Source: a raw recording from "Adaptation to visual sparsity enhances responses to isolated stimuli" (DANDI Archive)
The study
The authors use two-photon imaging of genetically targeted neurons in the motion-vision pathways of the optic lobe of living, head-fixed Drosophila viewing light and dark patterns. They ask how these neurons adapt to stimulus sparsity, that is, whether contrast changes are rare and isolated or dense.

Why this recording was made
It is one of many, covering several cell types. Here Mi1 neurons (ON-pathway medulla cells) express GCaMP6f (brighter = more calcium; genotype listed as +;UASGC6f;R19F01) in a female, 2-7 days old. One optic-lobe plane, 930 nm excitation. Top panel: fluorescence, background-subtracted. Bottom panel: change from each pixel's median in this clip (grey none, white brighter, black dimmer), more heavily smoothed. The clip is one minute (0 to 59.69 s, 195 frames, about 0.31 s apart), starting 4.4 min into a 13 min recording. Each frame averages 4 raw frames, so faster events are blurred; times assume 13 frames/s (the file also carries a conflicting rate of 3). Stimulus identity and times, and spatial scale, are not recorded. Speckle is photon noise; paired black and white edges may be tissue motion; faint stripes may be stray stimulus light. No motion or bleaching correction was added to the authors' own motion correction. The view may be rotated or mirrored. The clip was not chosen for its content and may be uneventful.

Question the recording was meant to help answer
How does calcium in Mi1 neurons change during visual stimulation, and does this depend on stimulus sparsity?

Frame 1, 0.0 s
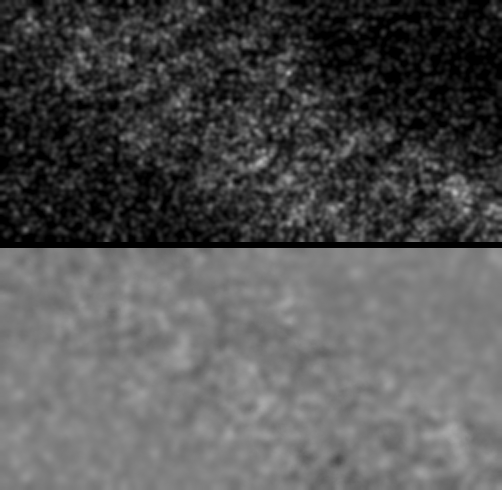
Mi1 neurons are columnar cells of the fly medulla, about one per column, so together they map the visual field point by point. From other work, photoreceptors drive the lamina cell L1, whose glutamate can inhibit Mi1 through chloride channels. Brightening hyperpolarizes L1, lifts that inhibition and lets Mi1 depolarize. The sign change is not made at one synapse alone: losing the glutamate-gated channel only in single target cell types spares ON responses, and GABA-gated channels also contribute (PMC6845231). Calcium then enters, and Mi1 passes a cholinergic ON signal to T4, where direction selectivity first arises. Mi1 signals with graded voltage, so GCaMP6f follows its drive only through a slow calcium readout. The experiment asks whether that response is rescaled when contrast changes are rare or dense, which could keep isolated events detectable without saturating the cell in busy scenes.

At this moment the Mi1 population sits close to its typical calcium level for the minute. Weak GCaMP6f fluorescence forms a broad diagonal belt of patchy neuropil, probably arbors from several neighbouring columns cut by the plane, though single cells and layers cannot be identified. The change map is nearly flat, with a few faint raised patches inside the belt and small lowered spots near its lower edge. These could be modest column-to-column differences in activity, but photon noise or slight tissue shift could produce them too. There is no coordinated response yet.

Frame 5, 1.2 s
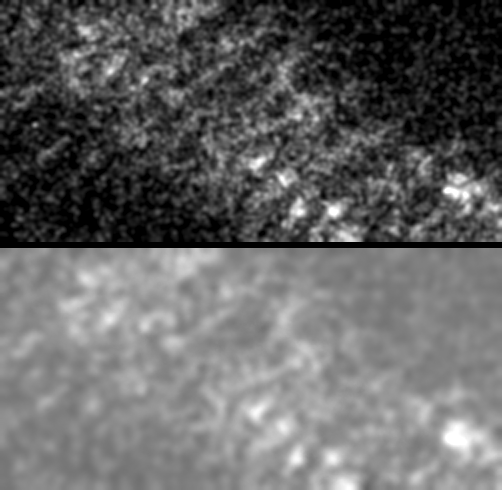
Mi1 cells across the imaged patch have just taken up calcium together, the first coordinated response of the clip. The population stayed near baseline through 0.9 s, and then within one frame GCaMP6f brightened along nearly the whole belt. The rise is far larger than the earlier flicker. Tissue shift is an unlikely main cause because the bright patches have almost no dark partners, and stray light is unlikely because the unlabelled corner stays dark.

The jump fits many columns being depolarized at once, probably by a widespread light increment releasing them from L1's glutamatergic inhibition, though the stimulus was not recorded. Calcium rises most in a row of compact, separated spots along the belt's lower edge and in a larger cluster farther along it, with a weaker, diffuse rise elsewhere. The spots may be arbors or terminals of neighbouring columns, where calcium channels are concentrated, or simply the columns driven hardest. Some lie near the earlier lowered spots, so those sites may have been resting low.

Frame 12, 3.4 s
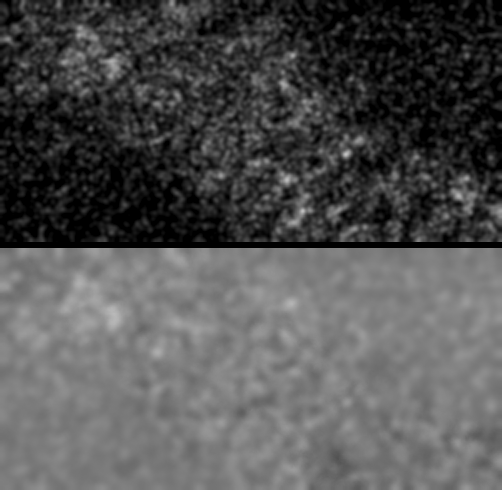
The Mi1 population has finished its calcium transient and returned close to its median. Calcium stayed high until about 1.8 s, fell clearly by 2.5 s and was nearly back to baseline by 2.8-3.1 s, while the arbors held their positions. The cells probably lost their depolarizing drive, either because the light dimmed and L1's glutamatergic inhibition returned, or because the response adapted under steady light. Calcium clearance and GCaMP6f unbinding slow the visible fall, so voltage probably recovered sooner.

The columns did not all peak together, which refines the earlier note: several lower-edge spots were already strong at 1.2 s, whereas the cluster at the belt's opposite end kept rising to 1.5-1.8 s. A stimulus crossing the retinotopic map could cause this lag, as could differing arbor kinetics. That late cluster still holds slightly raised calcium, while some lower-edge sites dip just below median, perhaps an after-inhibition, though the dip is near noise.

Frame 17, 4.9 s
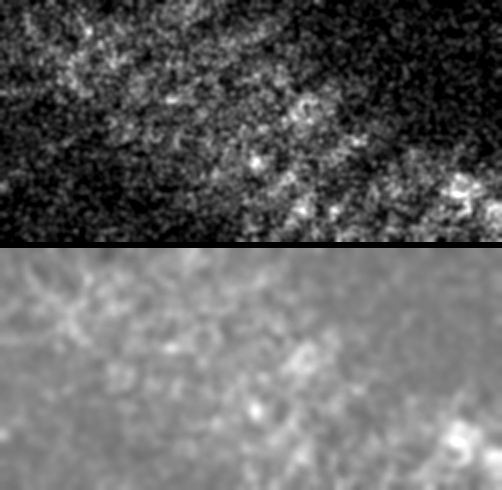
Mi1 cells are taking up calcium again across the belt, but this second response builds more slowly than the first. The population stayed near median through 4.0 s, then GCaMP6f rose over the next three frames and may not have peaked. The unlabelled corner stays flat and most bright patches lack dark partners, so widespread depolarization fits better than stray light or tissue shift, though small movements still reshape some spots.

Both ends of the belt begin together at 4.3 s with nearly equal average rises, so the drive reached many columns at once. A few small arbors stand out within it. At the end opposite the earlier late cluster, a site at the field's edge is already strong at 4.3 s, as is one lower-edge spot. A larger neighbour of the edge site climbs steadily and by 4.9 s is among the strongest; it can be called the leading site. A site midway along the belt is also strong by 4.9 s, while the earlier late cluster rises only modestly. A gradual or patterned light increment could ramp the population while driving some columns hardest. Unequal gain or GCaMP6f expression could also make those sites stand out.

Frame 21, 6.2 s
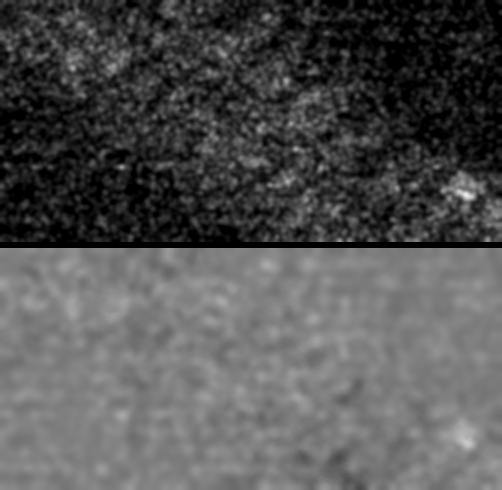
The Mi1 population has completed its second calcium transient: GCaMP6f peaked at 5.2-5.5 s, fell sharply by 5.8 s and is now near median over most of the belt. The peak rose about a third further above the typical level than the first response, although only about four seconds separate them, so the first left no obvious depression; stimulus strength is unknown. The drop takes about 0.6 s, somewhat faster than after the first response and not far from the indicator's own decay. The depolarizing drive therefore probably ended abruptly, as when light dims and L1's inhibition returns, although rapid adaptation is also possible.

The late cluster did not stay modest; it rose strongly at 5.2 s, reaching its peak together with the leading site. Measured against their own peaks, the two sites had begun alike, so any lag is only about a frame and gives little evidence for a stimulus crossing the map. The leading site responded more strongly and remains raised, perhaps because its larger calcium load takes longer to clear. A few lower-edge sites dip below median again, which makes after-inhibition slightly more plausible, though tissue shift could contribute.

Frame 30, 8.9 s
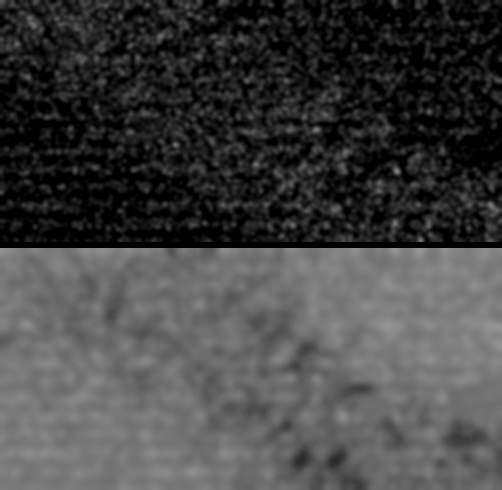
The Mi1 population has fallen below its typical calcium level and stayed there: most of the belt drops under median by 6.8 s and remains low, with only small fluctuations, through 8.9 s. The leading site, still raised at 6.2 s, loses its excess by 6.8-7.1 s and is now one of the deepest dips, along with the compact lower-edge spots.

A sustained dark phase could explain this, with L1 continuously releasing glutamate and holding Mi1 hyperpolarized so that little calcium enters. The loss follows the labelled belt and lacks matching bright partners, so sideways tissue shift or a stray-light change explains it poorly, although slight drift out of focus remains possible.

Earlier notes treated the median as rest, but it includes active periods, so the true undriven level may lie here. The dips may therefore show withdrawal of ongoing drive at the most active sites rather than a special after-inhibition.

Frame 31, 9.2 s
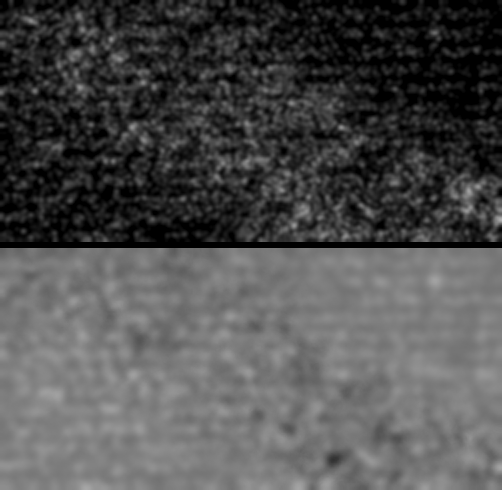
Mi1 calcium has begun to recover from its low phase: within one frame the belt rises from below median to near it, after about two seconds of staying low. GCaMP6f returns most clearly at the leading site, which was among the deepest dips and is again one of the brightest patches, and at one of the paired lower-edge spots. Its neighbour stays low, so recovery is uneven across the arbors.

The cells are probably being released from L1's glutamatergic inhibition as light returns, letting calcium enter again. Sites that had lost most calcium regaining most fits the idea that they are the most strongly driven ones, rather than damaged or drifting. A return to focus could also restore the signal, and faint stripes in the unlabelled corner suggest a little stray light. No site yet stands far above median, so this may be the start of a third response or only a return to moderate drive.

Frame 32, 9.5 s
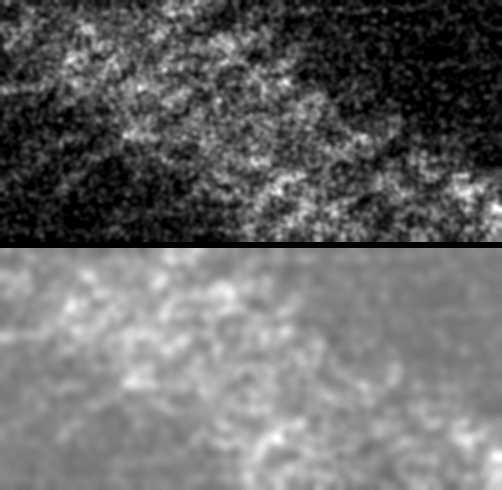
Mi1 cells across the belt now take up calcium together in a third coordinated response. In one frame, GCaMP6f rises from near median to well above it, both in compact sites and in the diffuse neuropil between them. The previously late cluster rises in the same frame as the leading site at the opposite end, so no lag is resolved here. That fits a widespread light increment releasing many columns from L1's inhibition at once. Two low lower-edge spots recover to above median but rise less than the strongest sites, so gain remains uneven.

The small rise at 9.2 s was probably the foot of this response: the fine pattern of the arbors had already strengthened then, not merely a diffuse glow, so calcium was entering even if some stray light was mixed in. From the floor at 8.9 s, belt fluorescence has climbed roughly fivefold within two frames. The faint stripes across unlabelled tissue run through the quiet period as well, so they give no latency for the response. The preceding quiet period may have restored sensitivity, but this is a guess without the stimulus record.

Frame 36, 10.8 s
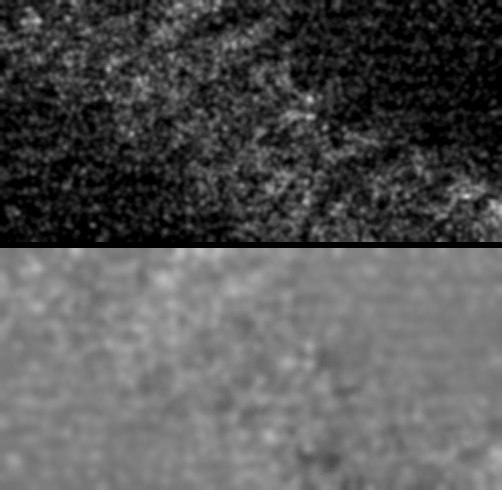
The Mi1 population has completed its third calcium transient: GCaMP6f stayed high through 10.2 s, began to fall by 10.5 s and is near median now. The fall resembles that after the second response, so depolarizing drive probably ended again, by dimming or adaptation, with indicator decay shaping the tail. Onsets near 1.2, 4.3 and 9.5 s are unevenly spaced, giving no sign of a fixed rhythm.

At 9.8 s, roughly parallel oblique streaks cross one half of the belt, and finer ones continue beyond its edge. These are probably Mi1 neurites running along columns, made visible by raised calcium, a slight change of plane, or both. That half is brightest then, whereas compact sites in the other half strengthen at 10.2 s. The columns may be driven in sequence, but the reshaping of structures between frames means movement could mimic this lag. A few sites dip below median, without the broad depression seen from 6.8 s.

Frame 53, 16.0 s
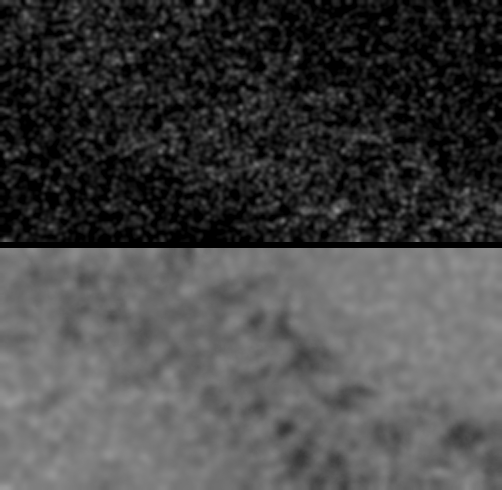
The Mi1 population has settled into its longest quiet period so far. GCaMP6f drops below median across most of the belt by 11.7 s and stays low through 16.0 s, with no coordinated response in the frames examined. The fall is complete within about a second, but the following four seconds bring no clear further decline. This plateau suggests calcium near an undriven floor, as expected if darkness or little contrast leaves L1's glutamatergic inhibition in place; more hyperpolarization would hardly lower the signal.

The deepest losses recur at the leading site, the lower-edge spots and patches midway along the belt, much as in the earlier low phase. These arbors probably carry the most ongoing activity when driven, although denser GCaMP6f would also deepen their dips. The belt remains faintly visible and the dips stay largely in place, so sideways movement is an unlikely cause, while a focus shift cannot be excluded. A pause this long could restore sensitivity, but only the next response can test that.

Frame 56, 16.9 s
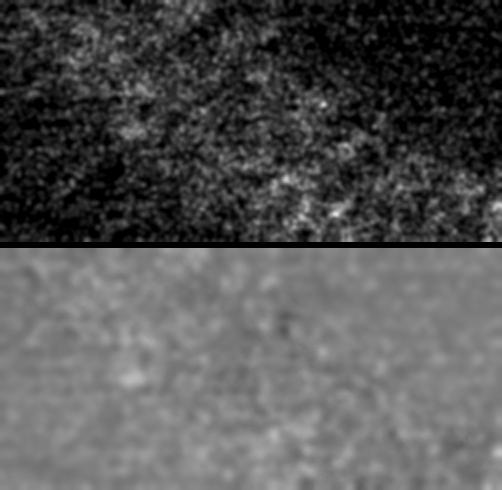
Mi1 neurons end their long quiet period with an abrupt rise in calcium across the belt. GCaMP6f stays low through 16.6 s, then climbs within one frame from below median to around or slightly above it. One compact lower-edge site and a cluster toward the belt's opposite end rise most clearly, while some strongly dipped sites only regain median or remain slightly low. The unlabelled corner brightens little, and the fine pattern of the arbors returns in place, so stray light or a complete loss and return of focus explains the change poorly.

The cells were therefore quiet but still responsive. A light increment probably relieved L1's glutamatergic inhibition and let calcium enter. Faint stripes, if stray stimulus light, were present throughout the pause, so the display was probably lit while Mi1 stayed at its floor. That favours an unchanging scene rather than a dark one as the reason for the pause, as expected of a cell that responds mainly to light changes, but the stripes mark no onset. Because this rise starts from the low phase, its modest level above median understates it. A single frame cannot show whether the pause restored sensitivity.

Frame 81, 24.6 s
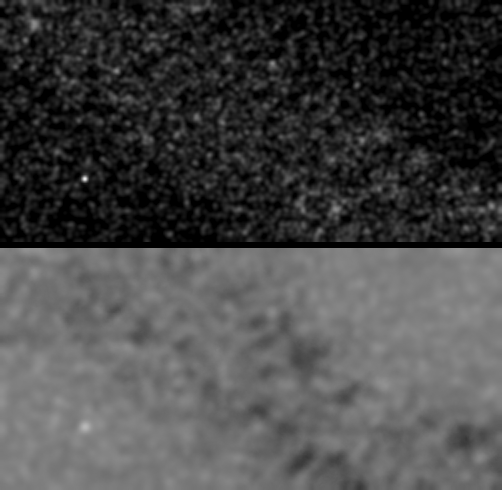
The Mi1 population leaves its long quiet phase in four separate calcium transients. GCaMP6f peaks at 17.2, 19.1, 20.3 and 22.2 s, with lows at 18.5, 20.0 and 21.2-21.5 s, then stays at its floor from 23.1 to 24.6 s. Each rise takes about one to three frames and the fall about a second. The unlabelled corner hardly changes, so repeated light increments, each relieving L1's inhibition, remain the likeliest cause.

The first response after the pause is as large as the second, and both are clearly larger than the last two: the rise from trough to peak is roughly equal for the first pair, under half that size for the third and about two-thirds for the fourth. Sensitivity could have been restored by the pause and then reduced by repetition, but weaker stimuli would look the same.

The late-cluster half responds much more than the leading end in the first, second and fourth rises, while the leading site joins mainly in the third. Drive may favour part of the retinotopic map, but focus could contribute. At 17.2 and 22.2 s oblique neurites cross the belt nearly at right angles and pass beyond it, fitting column-running Mi1 axons crossing a layer of arbors.

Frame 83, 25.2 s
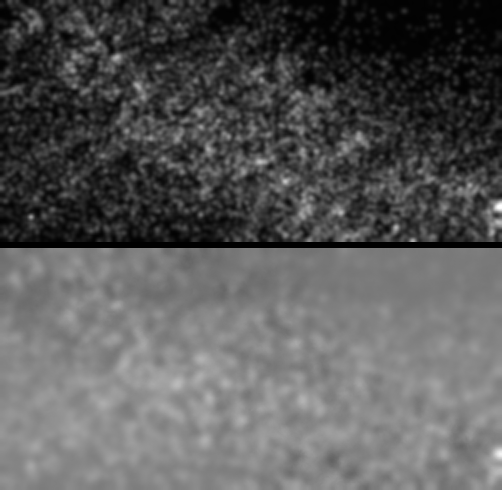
Mi1 cells leave the floor together as the light reaching the tissue changes character. At 24.9 s calcium is only starting to rise; by 25.2 s GCaMP6f is near or above median over most of the belt, and the leading end, middle and late-cluster end have gained about equally. The fine arbor pattern strengthens about twofold, so calcium has entered, although compact sites barely stand out.

A diffuse glow also spills beyond the belt's lower side while the upper margin dims. The fine stripes that crossed unlabelled tissue until 24.9 s vanish in this frame, and a broad bright band takes their place. If both are stray stimulus light, a new stimulus pattern has just begun and Mi1 responds within a frame or so, the clearest link between stimulus and calcium so far. The band adds to the brightness, so response strength is uncertain. The tissue itself keeps its position, so sideways movement is an unlikely cause.

The bright spot at the field's edge lies where the edge site responded strongly at 4.3-5.5 and 9.5 s, so it is probably that Mi1 arbor taking up calcium ahead of its neighbours, not new tissue entering view.

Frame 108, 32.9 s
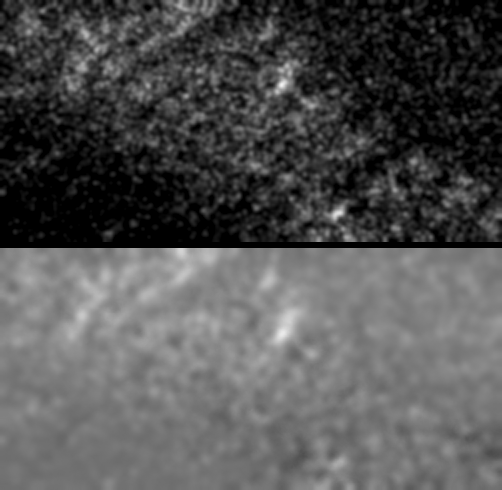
Mi1 calcium now swings rapidly without returning to its floor. Between 25.5 and 32.9 s GCaMP6f peaks at 26.2, 27.1, 28.3, 30.5-30.8 and 32.6 s and dips between, but the dips stop near median, well above the level of the earlier pauses. The cells probably receive frequent light increments whose calcium signals merge through the slow indicator. Broad bands of probable stray stimulus light flicker across unlabelled tissue throughout, in place of the earlier fine stripes, as expected if a different and perhaps denser stimulus is running. The bands add diffuse brightness, but the fine arbor pattern swings too, so most peaks include calcium entry.

The leading end joins the peaks at 26.2, 28.3-28.6 and 32.6 s and falls below median between them, whereas the late-cluster half and middle stay mildly raised. Stimulus contrast may favour part of the retinotopic map, but a tilt or focus shift could produce the same split.

One elongated site at the upper margin is raised from 27.1 s, strongest at 28.3 s and prominent again at 32.9 s. It lies roughly parallel to the oblique neurites, so it may be a stretch of a column-running Mi1 axon, although a plane change could expose both.

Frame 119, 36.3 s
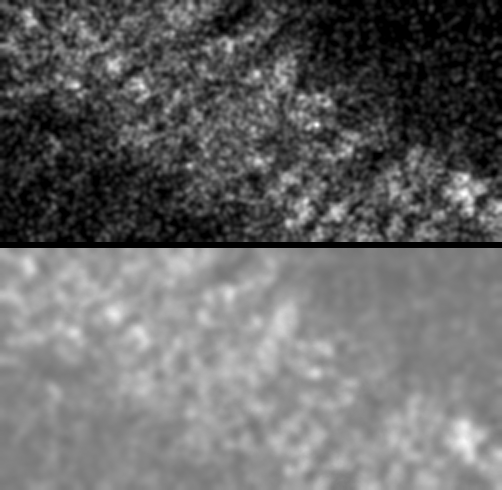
The Mi1 population responds along the whole belt again, in a rapid series of three calcium rises. GCaMP6f is near or below median at 33.5-34.2 s, rises within one frame at 34.5 s, eases by 35.1 s, rises again at 35.4 s, drops back to median at 35.7 s and then climbs higher through 36.0 and 36.3 s. Light increments about one second apart, each relieving L1's inhibition, probably drove them. The first two are similar in size and the last is about twice as large, so repetition at this pace caused no obvious depression; a stronger stimulus, merging of calcium signals or a better focus could explain the growth.

The late-cluster half dominates the rise at 35.4 s. The leading site, low for several seconds, joins the first rise and becomes the strongest site at 36.3 s, while compact spots in the late-cluster half rise too. Its columns were therefore still responsive, and the earlier split was a temporary bias in drive or focus.

The elongated upper-margin site fades by 33.5 s, then shows as a thin streak at 34.2 s while the belt is quiet. That shape supports a neurite, but the timing suggests plane change contributes to its appearance.

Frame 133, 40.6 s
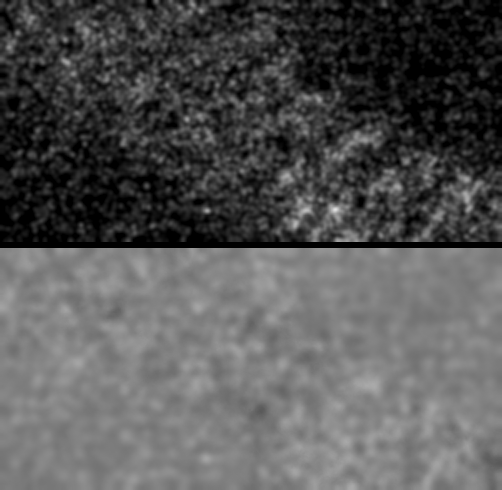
Mi1 neurons spend most of this interval with raised calcium, then lose it quickly. The rise seen at 36.3 s persists at 36.9 s and falls to only slightly above median by 37.8 s. Three short peaks follow at 38.5, 39.1 and 40.0 s, with GCaMP6f dropping by about half at 38.8 and 39.4 s between them. The elevation is therefore a train of closely spaced depolarizations whose calcium signals overlap, not one sustained response. The last peak is the highest, so the cells were not fading under repetition.

The balance between columns also shifts: at 36.9-37.2 s the belt's middle, near its upper margin, outshines the fading leading site, but both are strong at 38.5 and 40.0 s. The two sites recover together, so neither shows lasting loss of responsiveness.

GCaMP6f is close to median by 40.6 s. Around this time the broad flickering bands over unlabelled tissue end and fine stripes begin to return. If these are stray stimulus light, one stimulus epoch of about 15 s has just finished, and the calcium drop reflects withdrawn drive with L1's inhibition returning.

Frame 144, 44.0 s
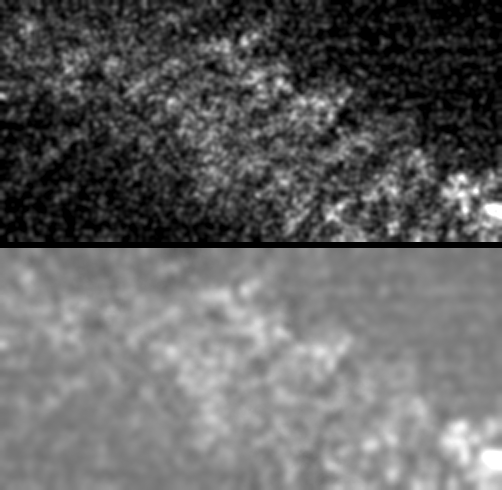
The Mi1 population gives two responses of different reach. From 40.9 s calcium rises at the leading end and in lower-edge spots, and by 41.2-41.8 s that end is strongly raised while the late-cluster half sits below median. At 41.8 s two compact sites are joined by a thin process, perhaps varicosities on one neurite. After a dip at 42.5 s, in which the leading end stays slightly raised, GCaMP6f climbs gradually over about 1.5 s to 44.0 s. The leading end is ahead throughout, the middle follows, and the late-cluster end gains least. Drive was probably local first, then spread over more columns as L1's inhibition lifted; a slow build like this differs from the single-frame onsets seen earlier, although focus could bias the pattern.

The edge site is bright at 41.2-41.8 s, weak at 42.5 s and bright again from 42.8 s, before most of the belt recovers. It lies where the edge site responded in the first three responses, so it is probably an Mi1 arbor of a neighbouring column driven early, not a thick neurite drifting through the plane. Oblique streaks beyond the belt at 44.0 s fit raised calcium in axons or some plane change, so response strengths remain uncertain.

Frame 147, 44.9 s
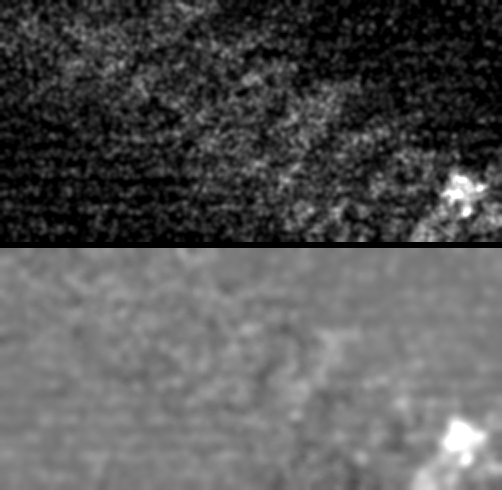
Calcium falls across most of the Mi1 population while the leading site surges. GCaMP6f along the belt is high at 44.0 s, slightly weaker at 44.3 s, lower at 44.6 s and near median at 44.9 s, so the widespread drive has probably ended or adapted, with indicator decay smoothing the fall.

Over the same interval the leading site, already raised at 44.0 s, becomes far brighter within one frame, stays intense at 44.6 s and then dims. Its lobed outline with a short stem is the same, in the same place, as during the responses at 1.2, 5.5 and 40.0 s, so this is a familiar Mi1 arbor rather than new tissue. Strong calcium entry into one column is therefore plausible. It peaks as the edge site beside it fades, so neighbouring columns may have been driven in sequence, as by a small or moving bright patch on the retinotopic map. Its surge exceeds the response of the rest of the belt, so a refocusing of this depth cannot be excluded, though the outline changes little.

Faint stripes at 44.9 s may be stray stimulus light; no new coordinated response has followed yet.

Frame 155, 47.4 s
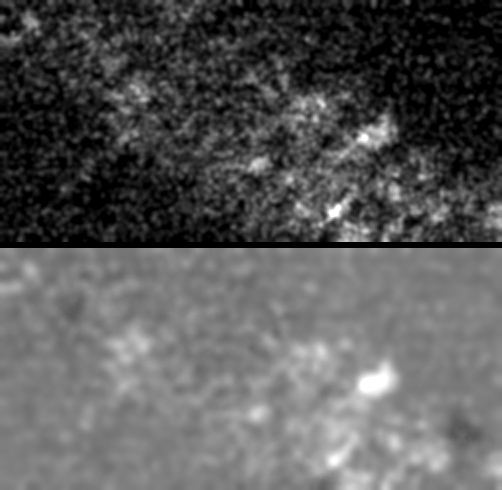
Mi1 neurons show a brief, patchy calcium rise, then the start of another with a different focus. At 45.8 s GCaMP6f climbs most in the late cluster, with a smaller rise toward the leading end and a weaker one midway along the belt. It fades by 46.2 s and is near median by 46.5-47.1 s. By 47.4 s calcium is up in much of the belt, this time strongest toward the leading end, while the late-cluster half gains little. Two light increments favouring different columns as L1's inhibition lifts would fit, but focus shifts could also produce this bias.

The leading site loses its surge by 45.5 s, brightens slightly with the rise at 45.8 s and is below median from 46.5 s. It stays low at 47.4 s while its neighbours respond, so this column is either not driven or less responsive just after its strong activation. Meanwhile a separate streak on the upper margin, faintly present throughout, gains a broad, lobed end at 47.1 s and brightens sharply at 47.4 s. This is probably another Mi1 axon with its arbor. Its brightening coincides with the belt's rise, so calcium entry is plausible, but its change of shape implies some plane shift too.

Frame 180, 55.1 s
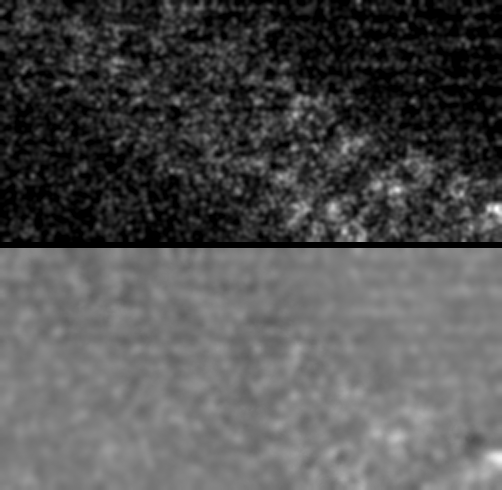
The Mi1 population moves from patchy responses to a quiet state near median. At 48.9 s calcium rises briefly along much of the belt, most strongly in the late cluster, the leading site and the edge site; the leading site again shows its lobed outline. Most of this is gone by 49.8 s. A second, local response follows at 50.2-51.4 s in the upper-margin site and its leading-end neighbours, while the late-cluster half stays near median and the leading site is low. Adjacent columns thus respond at different moments, as expected if small light increments lift L1's inhibition over different parts of the map, though focus could contribute.

The upper-margin site keeps its place but turns from a lobed patch into a thin oblique process by 52.6 s, then fades. This strengthens the axon-with-arbor reading. It also suggests that plane shifts contribute to its brightness.

From 51.4 s the belt varies little around median. By 55.1 s only weak leading-end patches remain raised, and the edge site has brightened again since 54.5 s with little response elsewhere. Unlike the long pause from 11.7 s, the belt does not sink broadly below median, so some drive probably persists.

